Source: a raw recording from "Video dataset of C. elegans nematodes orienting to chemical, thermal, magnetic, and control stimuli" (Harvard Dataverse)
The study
The authors filmed groups of wild-type adult C. elegans with a USB microscope, one movie per assay, to compare their behaviour in chemical, thermal and magnetic gradients or fields and in matching controls.

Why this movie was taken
It is one of several repeats of the current control for the magnetic assay. Coils carry the current used for a 0.65 gauss field, but antiparallel, so there is no net field, only any heat or electrical disturbance. Nominally 20-30 day-1 adult N2 worms were placed in a droplet at the centre of a 10 cm agar square; they can crawl away only once it is absorbed, at an unrecorded time. Single greyscale view, no fluorescent marker; worms are small bright curves that merge when clumped and may leave or re-enter. Only the central ~36 mm is seen (about 56 µm/pixel, inferred). 360 frames, 5 s apart, about 30 min (inferred; no timestamps). Undulations are not resolved. Background subtraction dims fixed features and long-stationary worms and leaves dark halos around clumps. Fixed rings or crosses are taken as plate features, reflections or pen marks of unknown meaning.

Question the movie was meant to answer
How do worms move and distribute from the centre over time when the coils produce no net magnetic field?

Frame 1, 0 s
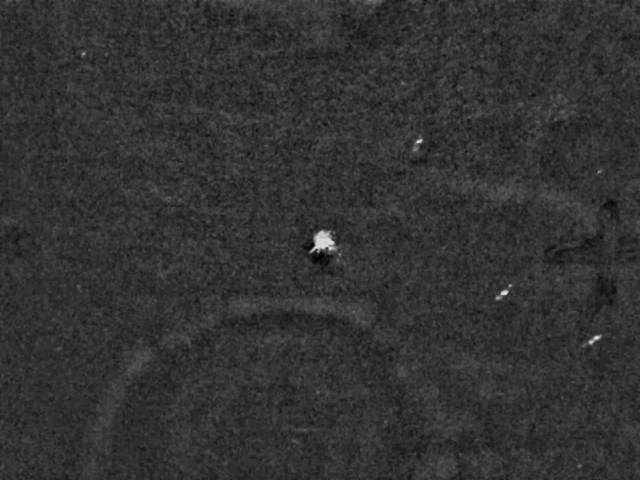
The system is a group of adult *C. elegans*, each a roughly 1 mm animal that crawls by passing dorsoventral bends along its body. Motor neurons drive alternating contraction of the body-wall muscles, and the bends push against the agar and its thin water film. In other work, worms explore by mixing forward runs with reversals and sharp turns, and sensory neurons bias these choices in a gradient. AFD neurons detect temperature and have been proposed, with dispute, to detect magnetic fields. Here the antiparallel coil currents cancel the field, so the movie asks how worms disperse when only heat or electrical disturbance could steer them.

Most of the group still appears to be held at the release point, packed into a clump about 1.5 mm across whose thin projections are probably heads or tails at its edge. Surface tension from leftover liquid probably holds them together, though the droplet itself cannot be seen. Release has apparently begun, because three worm-sized animals already lie well apart from the clump, one on one side and two farther out. All three are on the same half of the plate, but three animals in one frame cannot show a directional preference, and overlapping bodies prevent a count within the clump.

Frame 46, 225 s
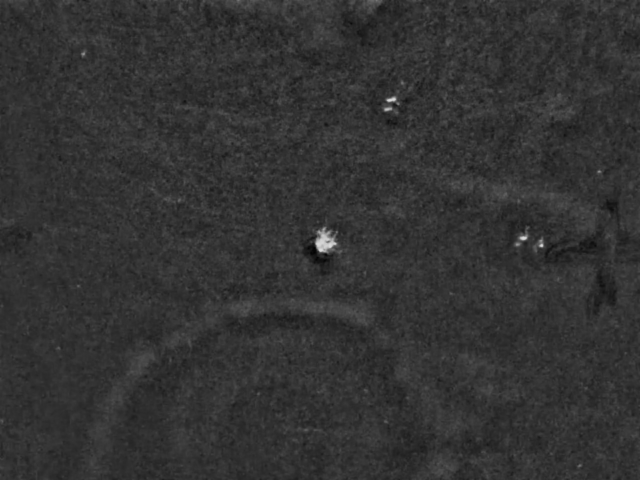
The clump still holds nearly the whole group, and no worm is seen crawling clear of it over nearly four minutes. Its outline keeps changing, from compact to ragged with projecting body ends, so the worms inside are actively bending but not getting free. Leftover liquid probably still pins them: in other work the surface tension of a liquid layer keeps worms confined, and swimming bends slip and gain little ground (PMC2430527). Release is therefore stalled rather than steadily under way.

The free worms already crawl well and keep turning. One of the two outermost ran to the view's edge within 30 s at about 0.25 mm/s. The other first arced inward and then ran out to the same edge by 50 s, with bursts near 0.3 mm/s. From about 95 s a worm re-entered there and lingered. Two were distinct at 160-165 s and moved back toward the centre so close together that they merged in view, until they stood apart again at 225 s; they are probably the same pair. The third moved outward about 2 mm, lingered from about 70 to 195 s, then backtracked about 1.5 mm. A reversal or turn would explain this, but head and tail are unresolved. These returns fit local search better than a steady directional drive.

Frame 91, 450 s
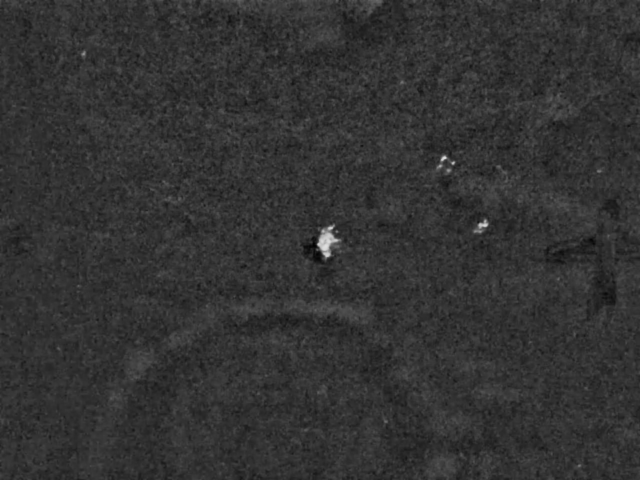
The clump still keeps its worms together, but the hold may be loosening. A worm-sized projection pushed from its edge around 410 s, and by 420-425 s two worms stood briefly clear, each about 2 mm from the clump's middle. Both were back against it by 430-435 s, so leaving its edge was not yet escape. The clump is now drawn out to about 2 mm, with body ends sticking out, so the worms inside are still bending. N2 worms are normally solitary foragers, so recapture by leftover liquid remains likelier than social clumping, although the strays could also have turned back themselves.

The free worms keep changing course. The two that lay close together at 225 s drew apart, went out toward the view's edge and returned, with runs of 0.2-0.3 mm/s, although crossings blur identities. The third drifted inward, ran outward at about 0.1 mm/s to over 10 mm by 330 s, then came back to about 8.5 mm and lingered. All three were distinct at 430 s; at 450 s two are bright and the third is probably a faint body nearby. Such looping fits local search, and three animals sharing one half is too few to show a bias.

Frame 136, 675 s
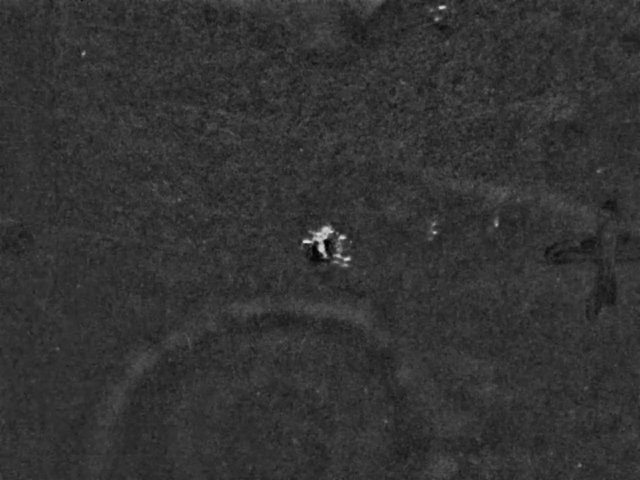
The worms at the release point are loosening more widely than before, but none has got away. The clump stayed restless, and at 650-655 s one worm stood about 2 mm off it before it was lost against the group by 660 s, as two had done near 420 s. By 675 s the clump had opened to roughly 2.7 mm across, with worm-sized bodies or body parts on opposite sides and more of them on the side facing the free worms. A thinning film that holds its edges less firmly would explain this, yet the quick return of strays suggests that it still pulls them back, or that they turn back themselves. A shared arousal is possible but less likely. Dark halos exaggerate the gaps.

Three free worms were distinct at 460 and 500 s. They looped between about 6 and 15 mm from the clump, often at 0.2-0.3 mm/s. Worms fade from view in some frames too quickly to have crawled out, so absence does not prove departure. Three are visible again at 675 s, one near the view's edge and two closer in. All remain on the same half, but this is still the same small number of early leavers.

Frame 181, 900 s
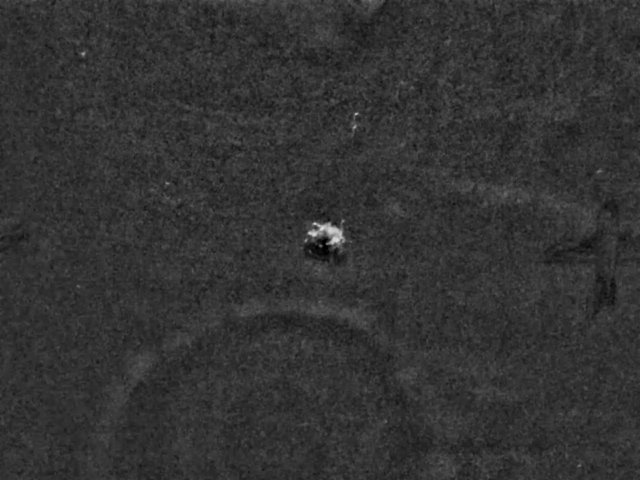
The group is gaining worms rather than losing them: free worms run back to the release point while the clump opens and closes, and by 900 s it is again a single mass about 2.3 mm across. One early leaver ran inward from about 5 mm after 745 s, lay 3 mm off at 755 s and was lost against the clump by 765 s. A second made a wide arc at 0.3 mm/s or more, came within about 4 mm by 785 s, skirted the clump at 2-3 mm to its far side by 825 s, then turned back and probably joined it by 840 s. It was therefore a visitor, not an escapee, and its passage breaks the one-sided pattern. A remaining film would capture any worm that touches it, but residual food or attraction between worms could also bring them back.

Strays from the clump stayed close. One stood off its edge from about 785 to 825 s and then drew back, and a faint one trailed from it around 860 s. The third free worm came in from the view's edge at about 0.05 mm/s and has lingered 6-7 mm from the clump since about 825 s. These paths suggest local looping and return rather than steady outward movement.

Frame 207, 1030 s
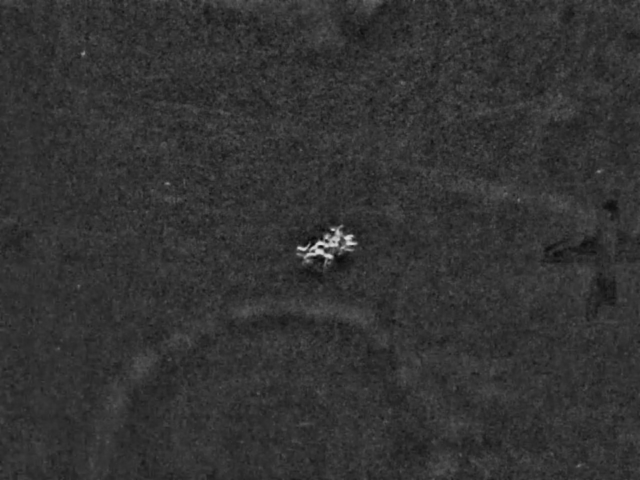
The worms at the release point are still held together, and the last free worms in view have probably rejoined them. They lie less stacked: the mass has spread from about 2.3 to 3.4 mm, and several separate, curved bodies show within it. A thinning film that flattens the pile would explain this, and bodies lying side by side fit capillary attraction between wet neighbours. It re-compacted partway through, so the spread may reverse as before. One worm-sized animal stood off its far side at 960-965 s but not by 985 s, so it probably did not get free.

The lingering free worm came inward to about 5 mm by 945 s, just as another worm peeled off the clump and reached a similar distance near it. By 960 s one of the two was lost where a body extended from the clump, probably having joined it. The other passed within about 3 mm, ran out to nearly 6 mm by 995 s at 0.1-0.25 mm/s, then turned round. It was under 3 mm away at 1025 s and is in contact with the mass, or hidden in it, at 1030 s. Leaving is thus reversible, through wet recapture, local search or some attraction to the group.

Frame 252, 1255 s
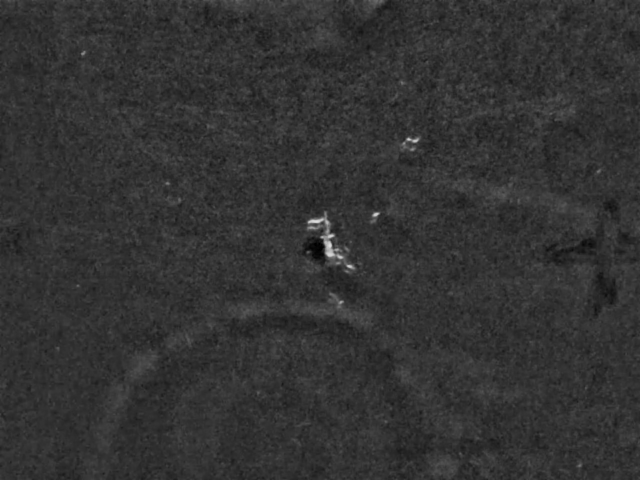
Worms are starting to leave the release point and travel. From about 1035 s no free worm was in view, so nearly the whole visible group was together again. It was compact near 1105-1120 s, then opened progressively: bodies stood off its edge by 1180 s, and by 1220 s worms lay about 2.5 mm out on two sides. One of these ran on to 7.5 mm by 1255 s at roughly 0.14 mm/s. Its two bright bars are probably bends of a single body. Another lies about 3 mm out, and a faint one is 3 mm off in a different direction. The runner moved at a normal crawling speed, so its bends now grip the agar.

Drying of the film probably loosened the hold, since worms peel off a few at a time rather than all together. Those remaining form a strung-out line beside a dark patch, probably the subtraction's imprint of where they long sat, so the core has shifted too. The departures diverge: one worm even stood about 2.5 mm out beyond the vacated side at 1240-1250 s before drawing back. Nothing here suggests a steering cue.

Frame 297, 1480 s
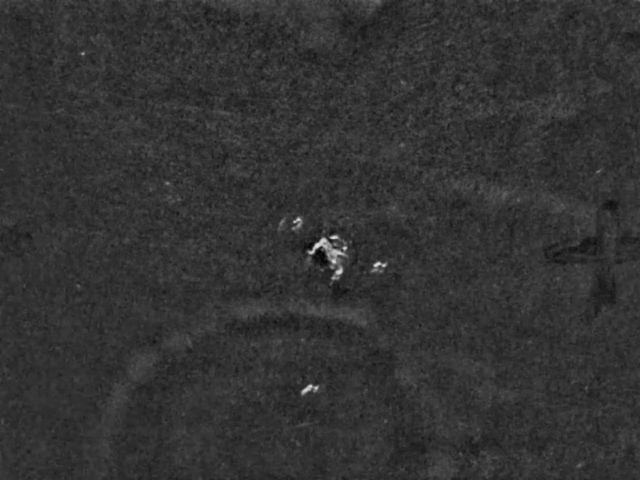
The group is leaking worms rather than dispersing: individuals peel away, but a core still bends and rearranges at the release point after nearly 25 minutes. It partly ringed the dark patch at 1290 s, formed a strand about 3-4 mm long by 1440 s, and is now a branched mass of roughly 2.5-3 mm. A shrinking wet area could hold the worms this way, although contact between animals could also slow them.

Leaving does not commit a worm to going far. One, probably the runner of 1255 s, wandered 5-8 mm out on the same side until about 1360 s, turned, and ran straight back at roughly 0.25-0.3 mm/s to the group's edge by 1380 s, where it was lost among the others. Another worm left on a different side: it lay 4 mm out at 1430 s, passed 9 mm by 1470 s at about 0.2 mm/s, then turned and is back near 8 mm now. These speeds are normal for crawling on agar, so both animals grip the surface well and reorient often.

Worms or small groups also lie about 2-3.5 mm out on roughly opposite sides. The divergent paths fit undirected exploration, though the numbers are too small to exclude a bias.

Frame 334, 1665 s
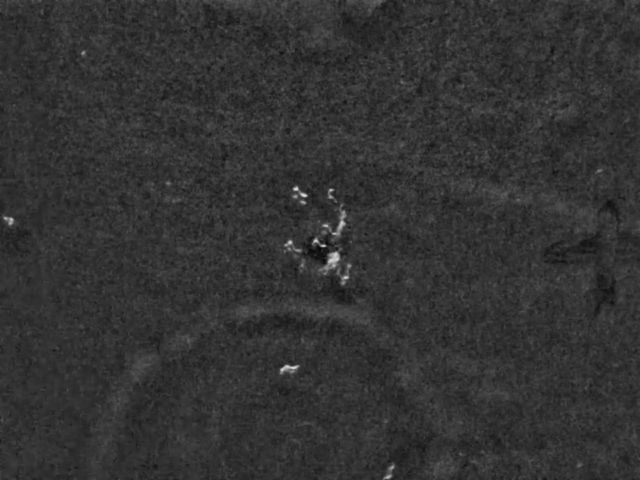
The worms are now dispersing more effectively, with crawlers radiating in several directions while the remaining group unravels. Of the nearby stragglers, one ran off by 1500 s and at least one probably rejoined the clump, which stayed about 3-4 mm long until 1635 s. It then opened within 30 s to about 5 mm, with a chain of bodies leading outward, a small group 3 mm away and a curved worm across the vacated patch. A failing wet hold would let bends push against agar, but earlier openings reversed.

Four worms made long runs. The straggler went out to nearly 13 mm by 1560 s, swung back to about 10 mm, then left the view near 1605 s. The worm 8 mm out at 1480 s turned outward and left across another edge near 1535 s. A third left the group about 1585 s and ran almost straight to a third edge by 1650 s, at about 0.25 mm/s; the worm at that edge now may be the same one returning. A fourth left the group about 1650 s and is already 7 mm out, at 0.25-0.3 mm/s. A worm 13 mm away has just entered from the edge. These divergent paths fit undirected dispersal better than a shared heading, though numbers remain small.

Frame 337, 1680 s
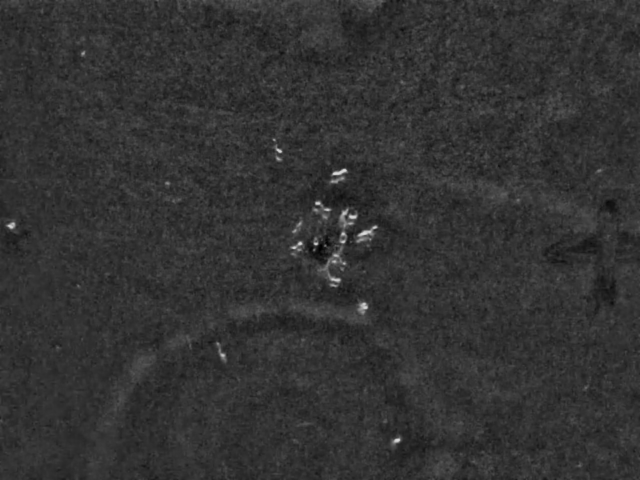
The clump has now largely broken up, with worms leaving the release point in several directions within 15 s. Its dense core, still about 1 mm of stacked bodies at 1665 s, thinned into a loose string, while about half a dozen worm-sized bodies or pairs now lie separately around the vacated patch. One worm ran outward to about 6 mm at roughly 0.18 mm/s. Two others, or pairs, reached about 4 mm on nearly opposite sides, and another moved off a third side at about 0.1 mm/s. Such simultaneous loosening fits the last film losing its grip, so that bends push on agar, though arousal by contact or disturbance is possible.

The worms farther out diverge too. The recent leaver that was 7 mm away runs on at 0.2-0.3 mm/s, within the range reported for N2 off food (PMC4814519). Another, which had entered from the view's edge, moved inward from 13 to under 12 mm, so returning worms still mix with leavers. The scattered headings give no sign of steering by the coils, although dispersal has barely begun.

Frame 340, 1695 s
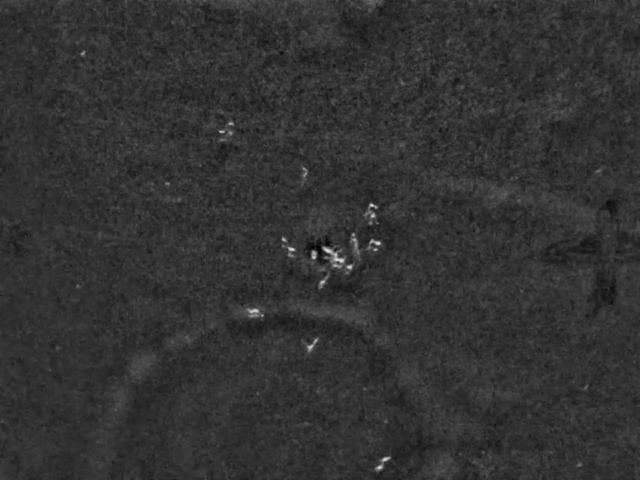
The release-point group stays loosened but has not emptied. Many worm-sized bodies keep rearranging within about 3 mm of the vacated patch, briefly touching in a crooked string before separating again, so "largely broken up" went a little too far. Persistent thin-film contact probably slows these worms, although turning locally on drier agar would look similar.

Worms beyond the group now crawl freely. One ran from about 6 to over 8 mm at roughly 0.2 mm/s, and another peeled off behind it, reaching about 4 mm. A third first skirted the group, then curved outward at roughly 0.25-0.3 mm/s; with steep bends gripping the agar, this is brisk off-food crawling if the timing holds. A fourth came back from about 8 to 5 mm and then veered sideways. The worm that had turned inward at 12 mm headed out again at about 0.1 mm/s, and the one beside the view's edge probably left. Such course changes fit undirected search, with no common heading, though fifteen seconds cannot exclude a weak bias.

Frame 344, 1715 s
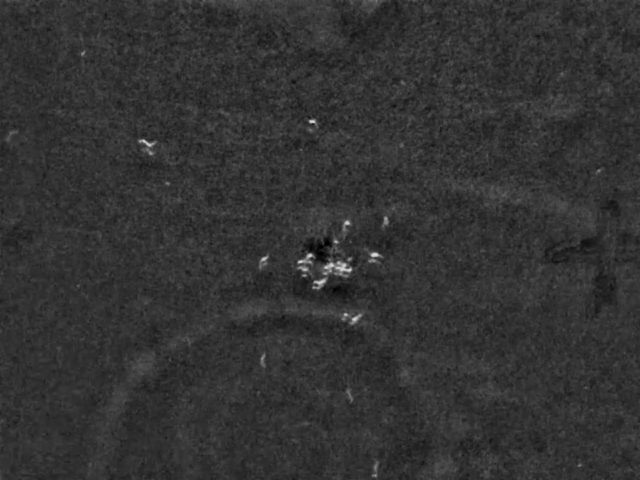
The release-point group keeps shedding and regathering worms. About five bodies stood apart on one side at 1700 s, but most drew back into a chain and then a denser core by 1710 s, before the group split into smaller bunches again. Residual wet film probably slows and pulls neighbouring bodies together, although off-food worms reversing locally could look similar.

Two worms did peel away, on different sides, but each curved at about 4-5 mm; one swung back to the level of the group, so leaving the clump does not commit a worm to moving out.

Beyond it, crawling is efficient. Two worms ran outward on one side, to about 11 and 7 mm at roughly 0.23 and 0.14 mm/s. Two others crossed paths and diverged to about 8 and 7 mm, the faster at up to 0.37 mm/s if their identities are right. That is brisk but below the roughly 0.5 mm/s possible for slip-free crawling on agar (PMC2430527). Another lingered near the view's edge, and a faint one probably re-entered elsewhere. Runs, turns and returns in several directions still fit undirected search.

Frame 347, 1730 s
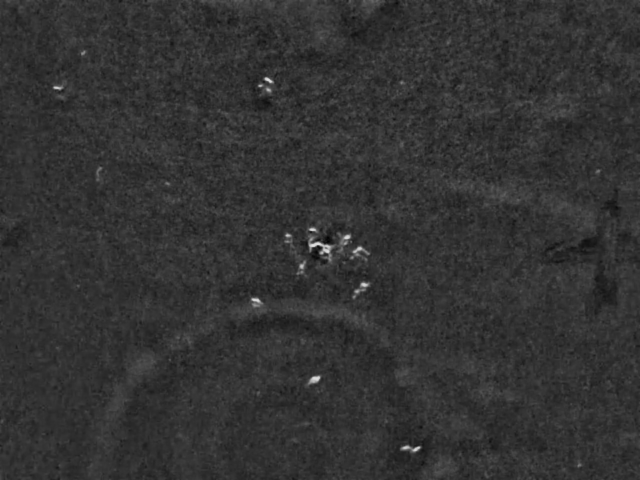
The release-point group has loosened further, and turning now seems to keep many worms there more than weak grip does. Its densest bunch has thinned, and about five small bodies or pairs stand around a remaining core that now crosses the vacated patch. One worm left the group's edge and reached about 3.3 mm, covering its last stretch at roughly 0.3 mm/s. The worm that had swung back apparently kept circling and rejoined the group. Brisk movement this close to the centre weakens my claim that residual film slows worms there, although it may still hold the core.

Farther out, undulation drives long runs: two worms reached about 9.5 and 12 mm at roughly 0.2 and 0.3 mm/s, and another probably left the view. Others arced instead: one passed the group at about 0.35 mm/s without joining, and one curved back from 8 to about 7 mm. The re-entered worm ran, then slowed. The speeds suggest vigorous off-food search, or inexact inferred timing or scale; the headings remain mixed.

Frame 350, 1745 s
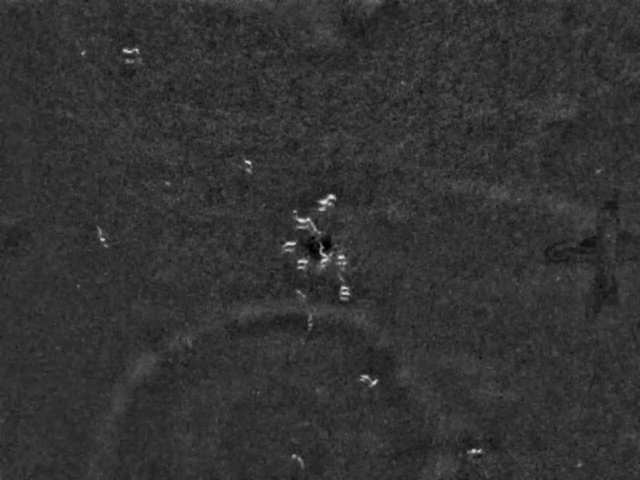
The release-point core has come apart: the bunch that crossed the vacated patch thinned within 5 s, and now only one slender, bent body, or two end to end, threads it while separate worms ring it. Film holding the core, which I still allowed last time, is becoming less likely, though earlier openings reversed. Stacked bright bars may be bends of a single body, so counts stay rough.

Turning now also feeds the centre. One worm nearly 5 mm out swung round and probably reached the group at about 0.3 mm/s. The worm that had run to 9.5 mm apparently reversed or turned and is back near 6 mm, although it was lost briefly. Meanwhile, one or two worms moved out to 3-4 mm.

Farther out, two worms crossed sideways at about 0.2 mm/s, one ran on to 14 mm, another moved inward from about 17 to 15 mm, and one entered from the edge. These mixed headings still fit undirected search.

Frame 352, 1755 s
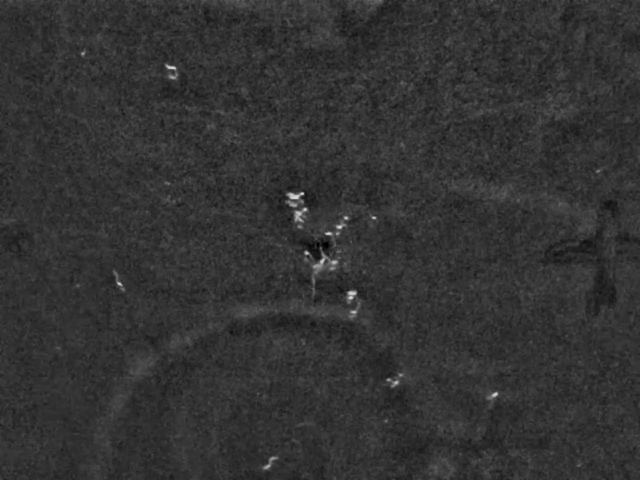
The release-point group is regathering, largely because worms keep turning back into it. The two bodies on one flank of the vacated patch no longer stand apart, and by 1750 s worms had bunched beside the patch. They now form a branched cluster, so "come apart" at 1745 s described only a brief opening. Surface tension could still draw touching bodies together, but returning worms offer a simpler explanation. One probably crawled back from about 4 mm at roughly 0.2-0.25 mm/s and now reaches the cluster as a thin, straight body. Another ran inward from 6 to about 3 mm at 0.35 mm/s and apparently met a worm at the group's edge.

Departures continue alongside: one worm reached about 3.4 mm on another side, while one or two others lingered at a similar distance.

Farther out, one worm moved inward from about 15 to 13 mm, another from 14 to 13 mm, and two others crossed sideways. In ten seconds, inward runs outnumber outward ones, but from several sides; this fits turning during search better than steering.

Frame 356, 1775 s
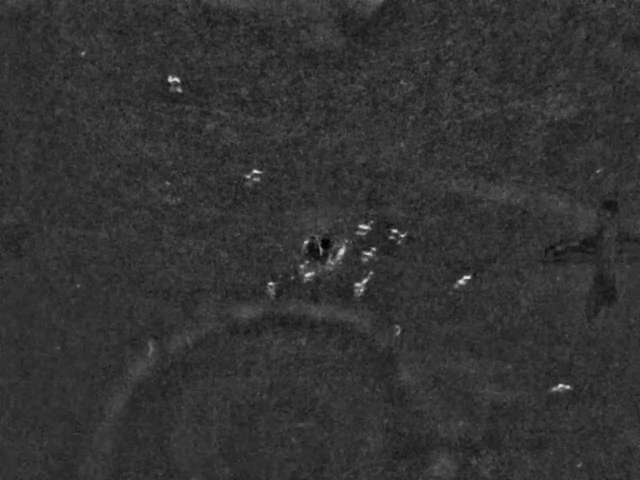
The release-point group is loosening again and now giving up worms that truly travel. The branched cluster I called regathering at 1755 s thinned by 1770 s, leaving a slender body across the vacated patch, a denser bunch on one flank and several separate worms 2.5-4 mm out. The worm that had reached 3.4 mm ran on to about 8 mm at roughly 0.3 mm/s. From the pair on another side, one apparently left for about 5.4 mm, while another arced around the group to over 4 mm. A further worm peeled off where the thin body had lain, at about 0.2 mm/s. Wet film therefore no longer seems to limit most of them, though one still lingers near 3.4 mm.

Farther out, one worm came in from 13 to 11 mm, then doubled back, as a reversal or sharp turn would do. Another headed in from 8.6 to 6.4 mm, one ran out to nearly 16 mm, one crossed sideways and one probably left. Outward runs now dominate near the centre, but in divergent directions, so undirected search remains the simplest reading.

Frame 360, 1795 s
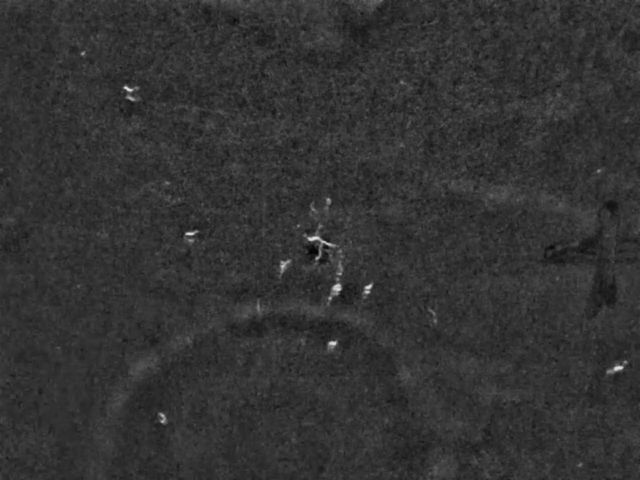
The system ends the movie only partly dispersed: single worms crawl off well, but some still gather at the release point. The flank group 2.5-4 mm out thinned. One worm ran from it to about 7 mm at roughly 0.24 mm/s, while others circled or drew in. Two or more slender bodies now overlap across the vacated patch in a T too long for one adult, and a faint chain leads to a bunch nearby. Brief contact, perhaps helped by surface film, would explain this, since neighbours still come and go within 5 s.

Farther out, several of the outward runs seen at 1775 s continued. The worm that had left for about 5.4 mm curved on to over 7 mm, and the one at 8 mm went on to about 10 mm, bending round before it was lost from view. The inbound worm instead passed the group at 5-6 mm, at about 0.2 mm/s, without joining. Three others moved toward the view's edges on different sides.

With no net field, scattered headings, runs and turns fit undirected search. The long delay was probably a wet hold on the clump, but a weak bias cannot be excluded from this one movie.

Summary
*C. elegans* crawls by alternating contraction of its body-wall muscles, so that bends push against agar through a thin water film. Runs, reversals and turns together make up its search. At 0 s most worms were held in a clump about 1.5 mm across, while three early leavers roamed one half of the plate. The clump's edges kept changing, so the worms inside were active, but it opened and re-closed for about 20 minutes (spread at 675 s, massed again at 900 s). Strays that came off its edge, from 420 s on, drew back. Leftover liquid probably pinned them by surface tension. The early leavers came back too: between about 755 and 1030 s they probably rejoined the clump, and no free worm was in view from about 1035 to 1220 s. After that a few worms separated at a time, at least one apparently running back by 1380 s. Between 1635 and 1680 s the group unravelled, and worms crawled out in several directions, often at 0.1-0.3 mm/s. Many then curved back, and the centre loosened and regathered repeatedly (1730-1775 s). At 1795 s worms were scattered across the view, with several still near the release point.

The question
The movie answers this partly. With no net field, the worms stayed at the centre for most of the recording (0 and 900 s), then dispersed late and incompletely (1665, 1730 and 1795 s). Once free, they mixed outward runs, arcs and returns on several sides, with no obvious common heading; this fits undirected search. The early one-sided pattern came from about three animals and did not persist; in the last two minutes the quadrant they had used most was nearly empty of far crawlers, which so few worms cannot interpret. In three other current controls, one field-cancelled control and one movie with the field on, most of the visible worm signal also stayed within about 5 mm of the release point to the end, so late release is not peculiar to this run. A weak bias, or an effect of coil heat or electrical disturbance, cannot be excluded: free dispersal lasted only minutes, identities blur at crossings, worms leave the view, and there is no current-off comparison.

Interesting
1. The clump loosened and re-formed for over 20 minutes, with worms leaking out from about 1220 s, before unravelling within about 45 s. This could mean that a drying film crosses a threshold where thrust beats capillary pull. I am moderately confident of a wet hold, less so of a threshold, because strays had already come off and returned since 420 s; contact arousal could contribute. Test: vary droplet volume and humidity while imaging the film edge.

2. Worms that left often circled or returned to the group, including, probably, all the early leavers, while others passed by without joining. Turn-rich local search, as known after removal from food (PMC12310198), could explain this, as could recapture by the wet clump or weak attraction to residues or neighbours. Confidence in returns is fairly high, in their cause low. Test: track single worms at high resolution after washing, with and without group-conditioned agar.

3. Late crawlers paused less than early leavers, rather than being capable of faster runs. Early leavers already ran at 0.25-0.3 mm/s in the first minute, but only about a quarter of their 5 s steps before 450 s exceeded 0.2 mm/s, against about 60% after 1665 s. A decline in reorientation with time off food, drier agar or arousal could explain it, or simply different individuals, since one lingering worm supplies many of the early steps. Confidence is moderate in the difference and low in its cause, because timing and scale are inferred. Test: calibrated, timestamped tracking of the same worms, with coils on and off.

